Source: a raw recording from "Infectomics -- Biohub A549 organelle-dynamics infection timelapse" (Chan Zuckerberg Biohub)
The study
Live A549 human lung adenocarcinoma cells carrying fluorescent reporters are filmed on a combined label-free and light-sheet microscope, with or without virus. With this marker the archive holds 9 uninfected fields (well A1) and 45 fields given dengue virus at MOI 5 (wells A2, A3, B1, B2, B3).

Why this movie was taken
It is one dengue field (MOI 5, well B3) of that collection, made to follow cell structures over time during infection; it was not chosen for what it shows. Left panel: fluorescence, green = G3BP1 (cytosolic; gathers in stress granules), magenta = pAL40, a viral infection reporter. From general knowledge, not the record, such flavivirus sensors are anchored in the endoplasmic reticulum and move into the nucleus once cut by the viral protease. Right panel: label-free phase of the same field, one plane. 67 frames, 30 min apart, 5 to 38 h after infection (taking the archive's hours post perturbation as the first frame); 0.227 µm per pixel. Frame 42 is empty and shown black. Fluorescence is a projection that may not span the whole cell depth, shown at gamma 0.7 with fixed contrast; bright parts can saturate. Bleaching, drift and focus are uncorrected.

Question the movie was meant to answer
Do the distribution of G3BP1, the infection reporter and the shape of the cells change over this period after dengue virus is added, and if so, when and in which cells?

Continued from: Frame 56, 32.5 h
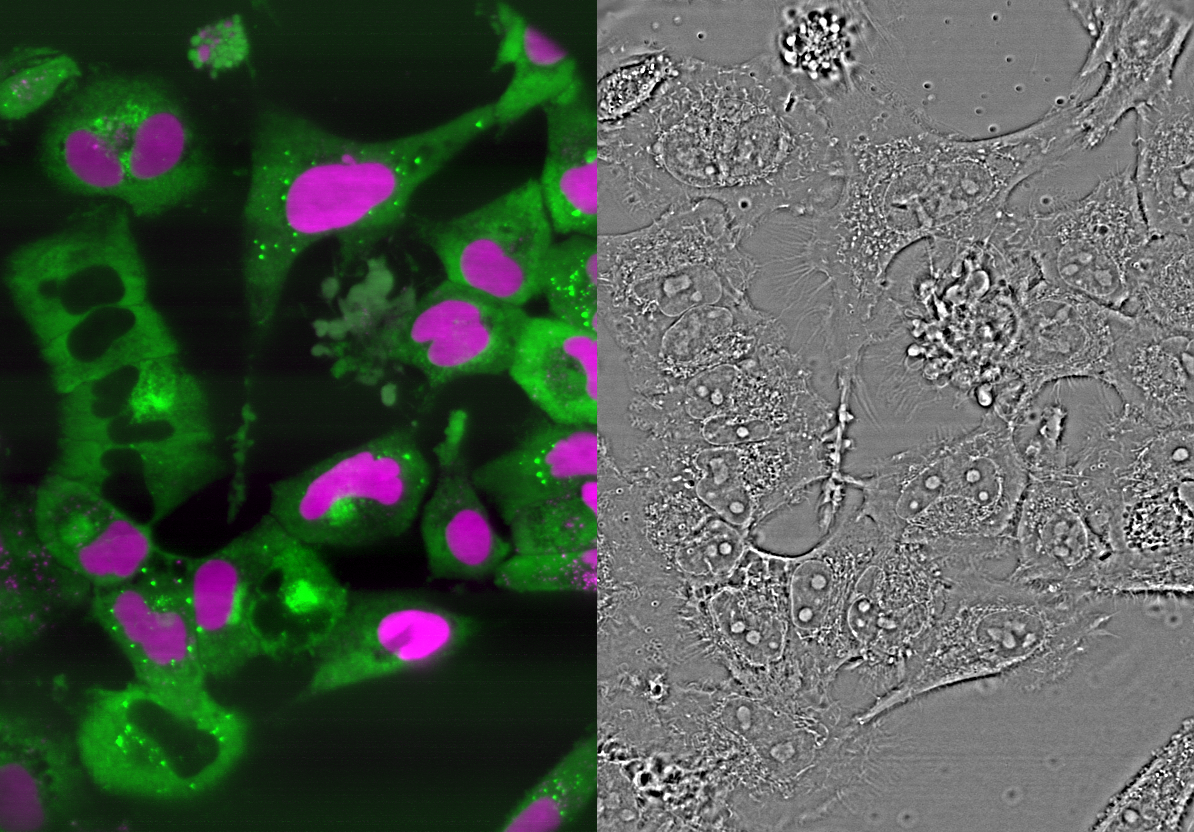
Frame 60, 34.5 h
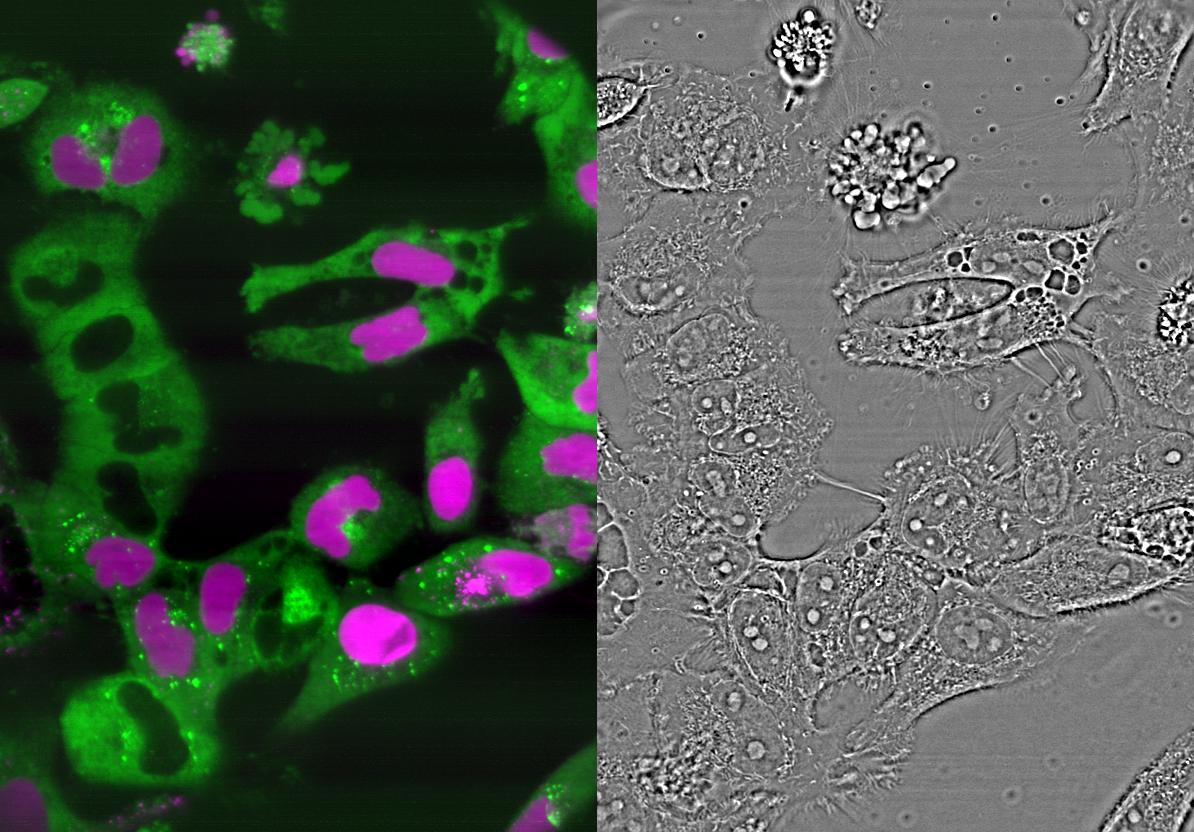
Death is now claiming more pAL40-positive cells, including the large neighbour I used as evidence that condensation need not precede death. Its G3BP1 puncta thin out, few remaining by 34.0 h while it is still spread; by 34.5 h it is refractile blebs around a shrunken nucleus. This apoptosis-like collapse came about 4 h after its puncta appeared. A puncta-rich cell at the field edge rounds into a ragged mass at 34.0 h, also probably dying. Condensation may mark stress that can end in death, but the multinucleate cell and others have survived it.

One of two positive cells beside the earlier corpse vacuolates: small G3BP1-excluding vacuoles at 33.0 h enlarge through 34.5 h, while its nucleus stays intact. Swollen endosomes or dilated ER remain possible. Both cells elongate around the remnant, perhaps filling vacated space; engulfment is not shown.

In the pAL40-dark chain, a perinuclear G3BP1 patch clears between 34.0 and 34.5 h without death, so condensation remains reversible.

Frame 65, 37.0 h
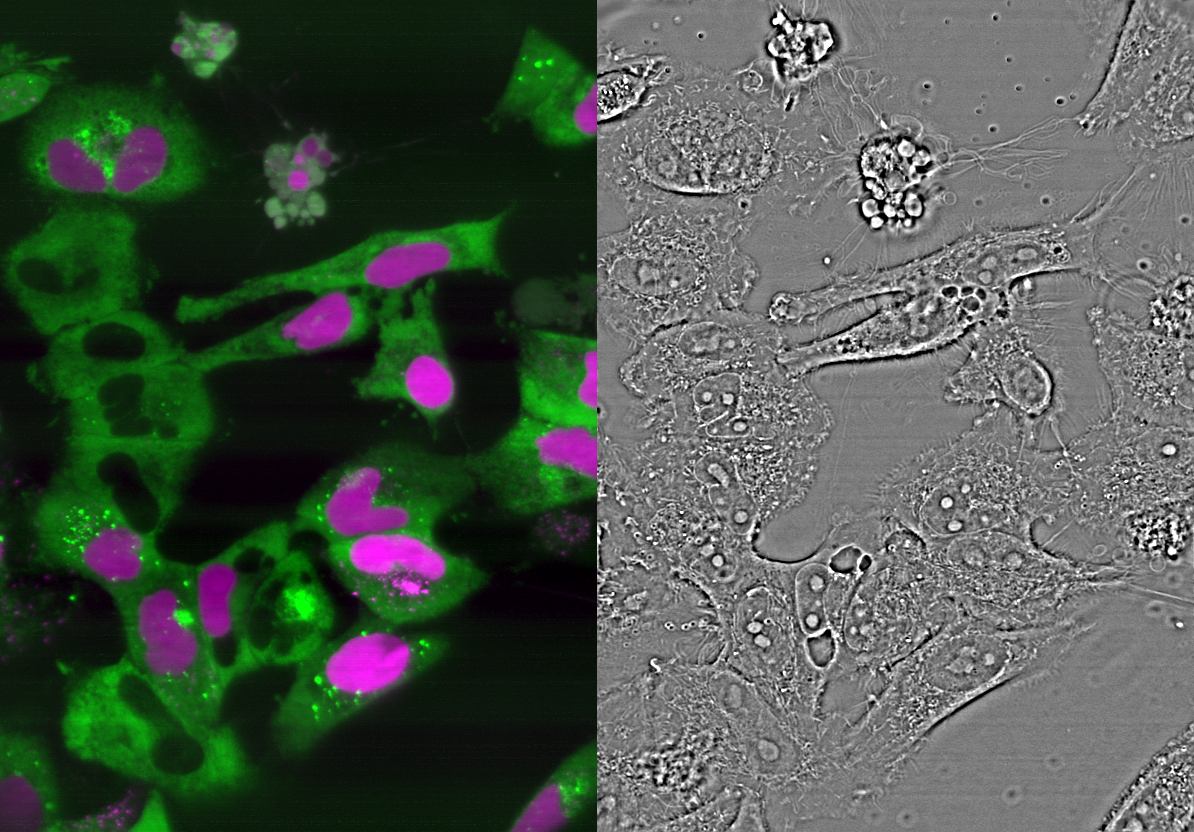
Stress stays reversible in surviving cells while dying ones break down further. The vacuolated pAL40-positive cell recovers: its vacuoles peak near 35.0 h and have mostly disappeared by 36.5 h. Its partner follows later, crowded with large vacuoles by 35.5 h and still holding several at 37.0 h. Both keep intact nuclei, elongate and reach toward neighbours, while another positive cell migrates up to join them, so protease-positive cells can still move.

G3BP1 condensation keeps cycling. In the indented-nucleus cell, the perinuclear patch gives way to scattered puncta by 35.5 h, while its incoming neighbour loses most puncta by 37.0 h. In the lower cluster, one positive cell instead gains a compact perinuclear body by 36.5 h, and the adjoining cell goes from puncta to a patch and back to puncta. Sharp-edged G3BP1-free spaces also open in that cluster by 36.0 h; they may be new gaps between cells or, where one presses on a nucleus, a vacuole. None of these cells dies here.

The large neighbour's remnant splits its pAL40 into several bodies, consistent with nuclear fragmentation, then loses G3BP1 as its blebs swell. Two field-edge corpses also lose pAL40 and G3BP1, probably through leaking membranes.

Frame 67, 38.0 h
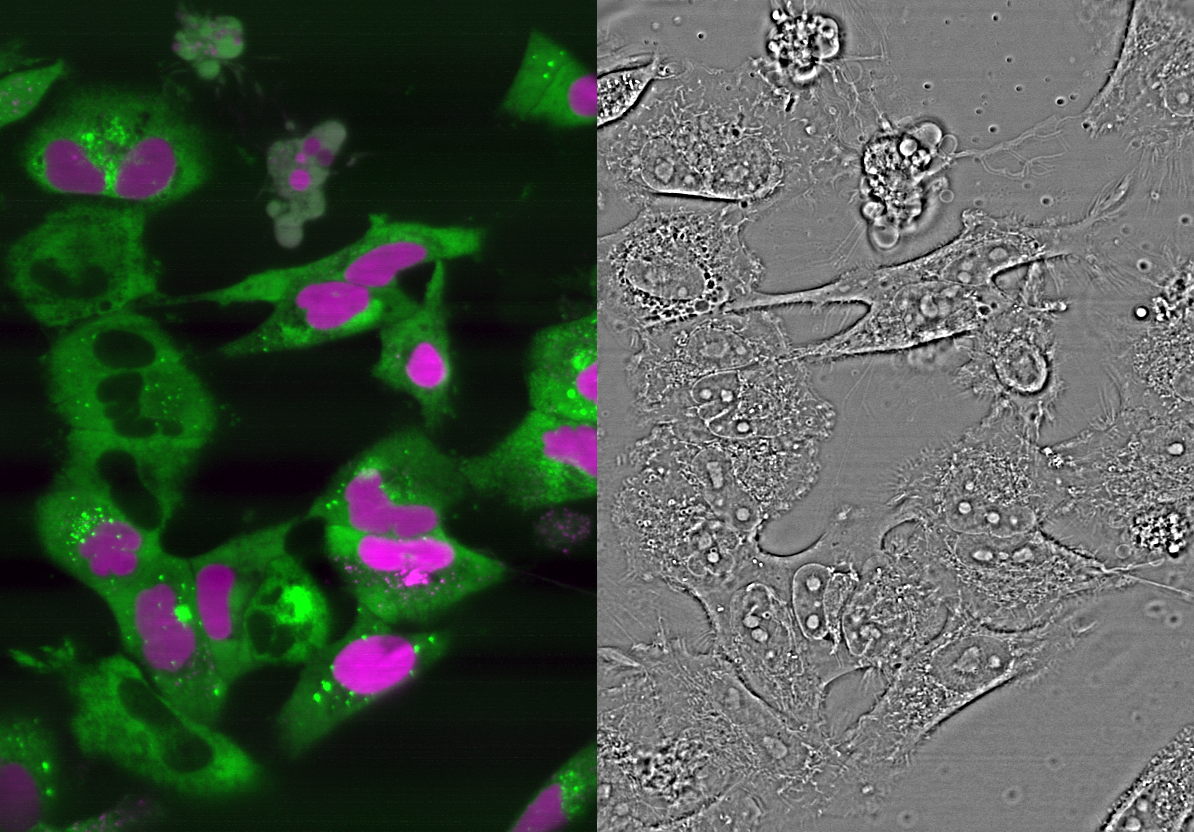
Stress and recovery still coexist at the end of the movie. A pAL40-dark cell below the multinucleate cell now vacuolates: small, sharp-edged vacuoles crowd around its nucleus by 38.0 h, so this response does not require visible reporter activation. Swollen endosomes or dilated ER remain possible. Its dark neighbour, diffuse at 37.0 h, fills with G3BP1 puncta at 37.5 h and clears many of them by 38.0 h, another rapid reversal. The partner of the first vacuolated positive cell, by contrast, loses nearly all its remaining vacuoles, but gains G3BP1 puncta at 37.5 h and perinuclear patches by 38.0 h. The two positive cells draw close together, the upper one still reaching toward the dark chain by a thinning process.

Sharp-edged spaces in the lower cluster close again, while its perinuclear body persists and the positive cell above gains puncta. No new death is evident; the large neighbour's remnant loses more G3BP1 as its blebs swell, fitting membrane leakage.

Overall, nuclear pAL40 rose around 8 to 14 h, while repeated G3BP1 condensation and death came later and unevenly. Uninfected fields show no such reporter entry and no build-up of G3BP1 bodies over 38 h, so dengue is the likely driver of both across the population, though not shown for any single cell.

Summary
Dengue protease is expected to cut pAL40 from ER membranes and release it into nuclei, while G3BP1 condenses when stress stalls translation. At 5 h, reporter-positive cells hold pAL40 in cytoplasmic puncta over faint nuclei, and G3BP1 is diffuse. Nuclear pAL40 rises gradually from about 8 h, is clear by 9 to 9.5 h and is widespread by 14 h, although some cells lag. A few cells never show it. Positive cells still divide as late as 30 h; their pAL40 disperses at mitosis and refills daughter nuclei, as a soluble pool would. G3BP1 condenses briefly in one multinucleate cell (12 to 15 h), starting as one of its small nuclei loses pAL40, then from 16 h in more cells, cycling between puncta, perinuclear patches and compact bodies. Vacuoles swell and shrink reversibly in some cells. Apoptosis-like collapse claims pAL40-positive cells at 30.0, 31.5 and 34.5 h, plus others near the field edges, while neighbours survive to 38 h.

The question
All three change. The reporter moves first: nuclei faint at 5 h are bright by 14 h in most reporter-positive cells, while the pAL40-dark lineages stay dark through 38 h. Uninfected nuclei stay as dim as or dimmer than their cytoplasm to the end, and other dengue fields repeat the rise, so this is very probably dengue protease; a similar sensor in U2OS cells moved from about 8 h (PMC9640912). G3BP1 changes later and unevenly, in both positive and dark cells (23.5, 30.5 and 38 h frames). The density of G3BP1 spots at least doubles by the end in three dengue fields but not in three uninfected ones. Early shape changes are mostly division and spreading, which uninfected cells share; vacuolation (26 h, 33 to 38 h) and blebbing collapse (30 to 34.5 h) come later, and in sampled frames uninfected fields show only isolated rounded, refractile bodies, some perhaps mitotic. The clearest deaths were in positive cells. The uninfected fields come from one well, dark cells may be infected without usable reporter, and no single death or G3BP1 body can be tied to virus in that cell.

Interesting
First, G3BP1 bodies remodel repeatedly: in one pAL40-dark daughter, a compact body opens into a ring, re-compacts, scatters and regathers (17 to 29.5 h). In other work, dengue suppresses stress granules, leaving few that oscillate sporadically in Huh7 cells (PMC5225315), so the cycling may be a leaky version of that block. The remodelling is clear; its identity is not. Poly(A) RNA FISH, cycloheximide and nocodazole would separate stress granules gathered along microtubules from another condensate.

Second, daughter nuclei often become deeply lobed within 1 to 2 h of division, including pAL40-dark ones (17 and 19.5 h). Uninfected cells do this too, so infection is not needed; chromosome missegregation or cytoskeletal squeezing is likely, as a trait of this line or a response to imaging. Histone and lamin labels with low-light controls would test this.

Third, perinuclear vacuoles swell and then vanish within hours without death (multinucleate cell, 26 to 28 h; two positive cells, 33 to 38 h). The reversal is clear, its compartment unknown. Zika virus makes ER-derived vacuoles that end in death (PMC6971992), unlike these. ER and endolysosomal markers, with staining for viral NS3 or double-stranded RNA, would show which organelle swells and whether those cells are infected.

